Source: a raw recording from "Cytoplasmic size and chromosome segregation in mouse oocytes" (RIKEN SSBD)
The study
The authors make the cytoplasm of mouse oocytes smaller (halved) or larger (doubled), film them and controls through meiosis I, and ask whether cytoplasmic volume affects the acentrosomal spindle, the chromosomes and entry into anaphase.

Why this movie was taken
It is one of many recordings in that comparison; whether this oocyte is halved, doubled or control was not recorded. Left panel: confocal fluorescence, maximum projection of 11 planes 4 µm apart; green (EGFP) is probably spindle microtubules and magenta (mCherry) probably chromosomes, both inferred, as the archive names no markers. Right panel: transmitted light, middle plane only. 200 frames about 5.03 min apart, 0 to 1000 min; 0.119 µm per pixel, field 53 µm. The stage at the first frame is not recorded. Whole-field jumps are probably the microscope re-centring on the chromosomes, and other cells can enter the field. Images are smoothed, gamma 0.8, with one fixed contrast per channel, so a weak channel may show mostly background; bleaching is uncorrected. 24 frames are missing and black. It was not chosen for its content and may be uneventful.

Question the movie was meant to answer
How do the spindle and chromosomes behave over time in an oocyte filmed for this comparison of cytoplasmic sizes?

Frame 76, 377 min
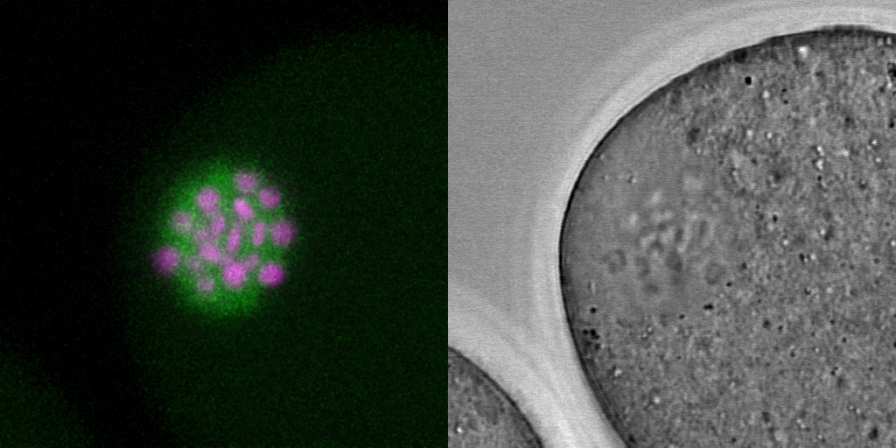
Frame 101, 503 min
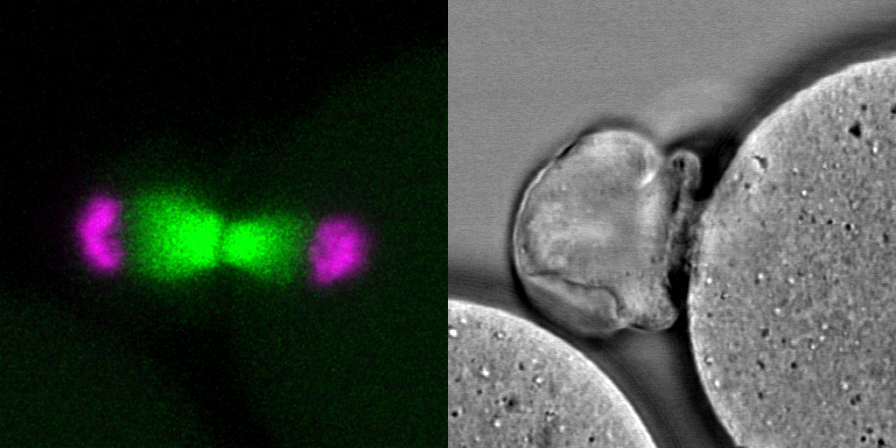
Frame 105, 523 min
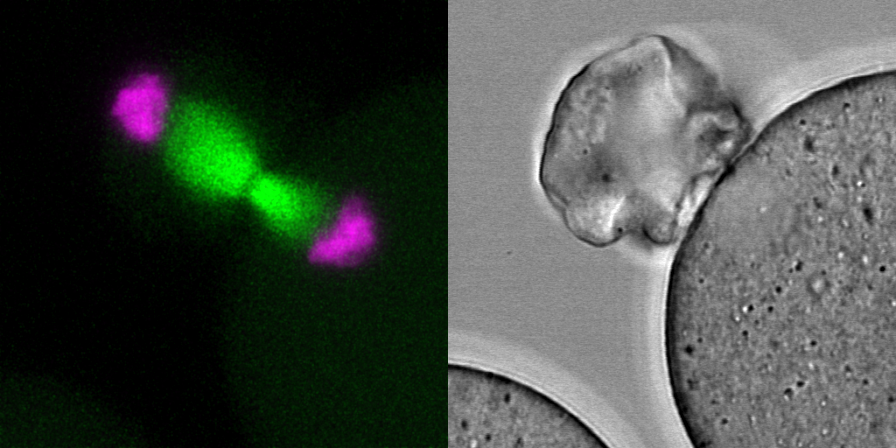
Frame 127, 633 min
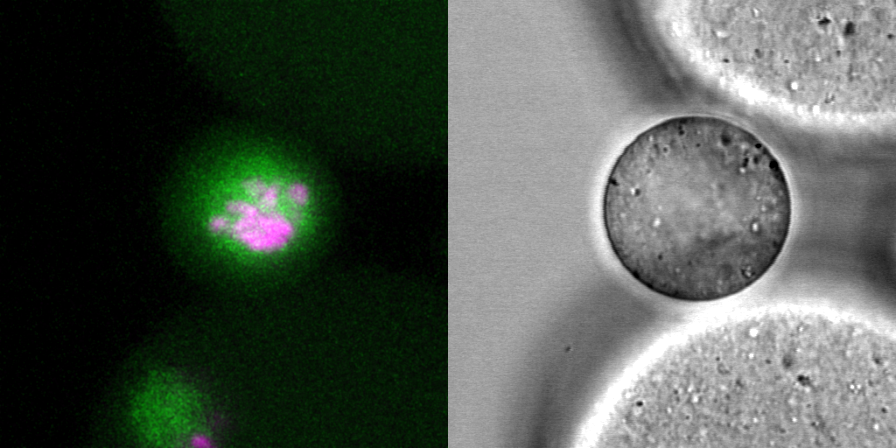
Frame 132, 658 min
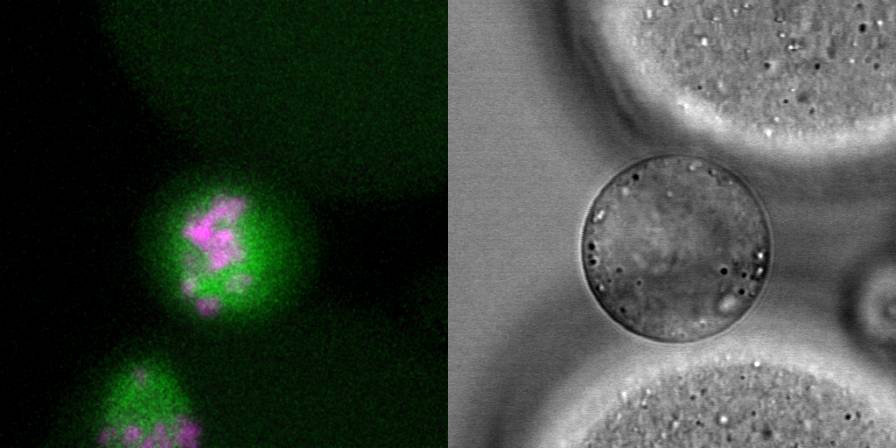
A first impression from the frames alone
Anaphase I begins with the spindle parallel to the cortex, under two bulges, and then turns into one of them. Seen: at 472-477 min the spindle lies nearly parallel to the near cortex. At 477 min two bulges flank a notch over its middle. By 482 min there is one bulge containing one spindle end, the axis has swung by about 40°, and by 503 min the division is nearly perpendicular to the surface. Known: paired protrusions followed by rotation are described in meiosis II eggs, whereas meiosis I is usually pictured as migration of one pole toward the cortex. Inference: in this oocyte, meiosis I may orient its division by symmetry breaking after anaphase onset. One bulge, over one chromosome set, would win and the other would collapse. A short distance to the cortex, for example in a halved oocyte, could favour this. Rolling of the whole oocyte may account for part of the swing.

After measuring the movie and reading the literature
First egg division starts sideways, then turns outward
In one mouse egg the first division started with its machinery lying along the cell surface beneath a notch flanked by two bulges, and within about 15 minutes it pointed outward so that one chromosome set left in a polar body, much as is already described for the second division.

What cannot be settled comes first: the data are projections at 5-min steps with one transmitted-light plane and no actin or myosin marker, so true 3D angle, the fate of the second bulge and the cause of the turn are untested. A test of rolling from granules failed.

The first meiotic division of a mouse oocyte is usually drawn as a spindle moving to the cortex with one pole leading. This oocyte begins differently. In the last 10 min before anaphase the spindle lies 0-18 degrees from the near cortex by two independent outlines. At frame 96 the chromosome sets are 9.6 um apart and equally deep (7.5 and 7.1 um), and the membrane has a sharp notch over the spindle middle with a bulge on each side. The two fits give 3 and 22 degrees there. Five minutes later the axis has swung 39 degrees in the image, to 44-47 degrees from the cortex tangent. By frame 99 it is at about 82 degrees, with one set inside and one outside.

A strictly perpendicular spindle would project along the cortex normal, so projection alone does not explain the start. Rigid in-plane rolling cannot change the angle to the cell's own cortex or the depths of the sets. An oblique spindle in depth remains possible.

Two of four oocytes clearly show near-parallel onset with two bulges: this one and 4_2_L2. L2 turned only from 20 to 51 degrees and then fell to 45, so it does not repeat the complete turn. In 1_31_L20 the bulge is lobed, but the plate is seen nearly face-on and no usable angle exists at onset. 4_2_L17 starts deep and central with one protrusion and shows neither. The complete turn is therefore secure in one of four. L2 is larger than the main oocyte (fitted radius 35-41 against about 29 um), which speaks against small size being required; treatments are unrecorded.

The source abstract does not mention this; its full text was not found. The geometry is largely known. PMC6168559 reports untreated meiosis I oocytes with non-perpendicular cortical spindles, early one-sided furrowing and, by its Fig. 8f caption, asymmetric outcome; it cites a parallel meiosis I spindle turning 90 degrees. Two protrusions, rotation and collapse of one are established for meiosis II (PMC8448345; PMC3179692).

The observation stands. Symmetry breaking after anaphase onset is a reasonable but unproven reading; 'one bulge wins, the other collapses' was not seen. What may be unprinted is only the paired-bulge stage in meiosis I. It is a new case of a known kind, of modest interest.

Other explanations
1. Rolling of the whole oocyte explains all of the swing: about 5-10%; a contribution is likely. For: oocyte and focus shift at frames 97-99. Against: the angle to its own cortex and the set depths change (7.5/7.1 to 12/-13 um), which rigid in-plane rolling cannot do. The landmark test failed: correlations 0.20-0.32 across frames 88-97, although a synthetic 25 deg rotation was recovered at 0.97.
2. Oblique spindle with one pole already nearer the cortex in depth, advancing pole-first: about 15%. For: 17-18 deg at frame 95, set depths unequal by about 5 um there (the halves of an unsplit plate, so weak), no z data. Against: equal depths at frame 96, notch over the midzone.
3. Projection artefact: could hide an out-of-plane tilt and shorten distances. A strictly perpendicular spindle would project along the cortex normal, so it could not produce 0-18 deg at aspect 1.4-1.5. The two bulges are in a single transmitted-light plane, not a projection.
4. Second bulge is a neighbouring cell or focus artefact: under 5%. Against: in focus and continuous with the outline at frame 96; neighbour lies elsewhere; L2 shows two as well.
5. Small (halved) cytoplasm favours it: cannot tell, about 20%. For: main radius about 29-30 um against 35-41 um in L2. Against: the larger L2 also starts near parallel. Treatments are unrecorded and fits vary.

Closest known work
Nearest: PMC6168559 (opened). Same: untreated meiosis I oocytes, many cortical spindles non-perpendicular at anaphase onset (distance measured in n=14, against 16 perpendicular), furrowing about 10 min earlier and only at the near cortex, midzone-to-cortex 7.1 um (here 7-11 um); the Fig. 8f caption suggests it shows a non-perpendicular cortical spindle reaching extreme asymmetry. It cites Elbaz 2010 for a parallel meiosis I spindle turning 90 deg after anaphase. Differs: non-perpendicular means only over 10 deg from the normal; paired bulges in meiosis I are not described in the passages read.
PMC8448345 (opened): meiosis II; two protrusions, midzone invagination, rotation, collapse of one protrusion, symmetry-breaking model. Same sequence, other division.
PMC3179692 (opened): meiosis II; one-sided midzone furrow and cap protrusion rotate the spindle.
PMC3690527 (opened): cortical Cdc42/N-WASP cap in meiosis I and II; no paired meiosis I bulges in passages read.
PMC7341875 (opened): meiosis I spindle migration; only spindles that kept their orientation were included.
Elbaz 2010 and Sharif 2015: searched, not found, not opened.
Left as possibly new: the paired-bulge stage in meiosis I, in 2 of 4 oocytes clearly.

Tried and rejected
First cortex fit caught cytoplasmic granules; replaced by a check and checked with an independent outline in a check. Granule registration for rolling failed on the data although its control worked, so it says nothing. L20 outline angles, first used as support for parallel onset, are withdrawn: the plate is face-on. L17 tangent angles (89, 61, 46 deg) are not meaningful for a deep central spindle. Angles in main frames 86-92 not used (round outline). Oocyte size (radius 25-31 um by a check-33 um at frames 96-104 by) not secure enough to assign treatment. Neighbour-cell origin of the second bulge rejected by eye.

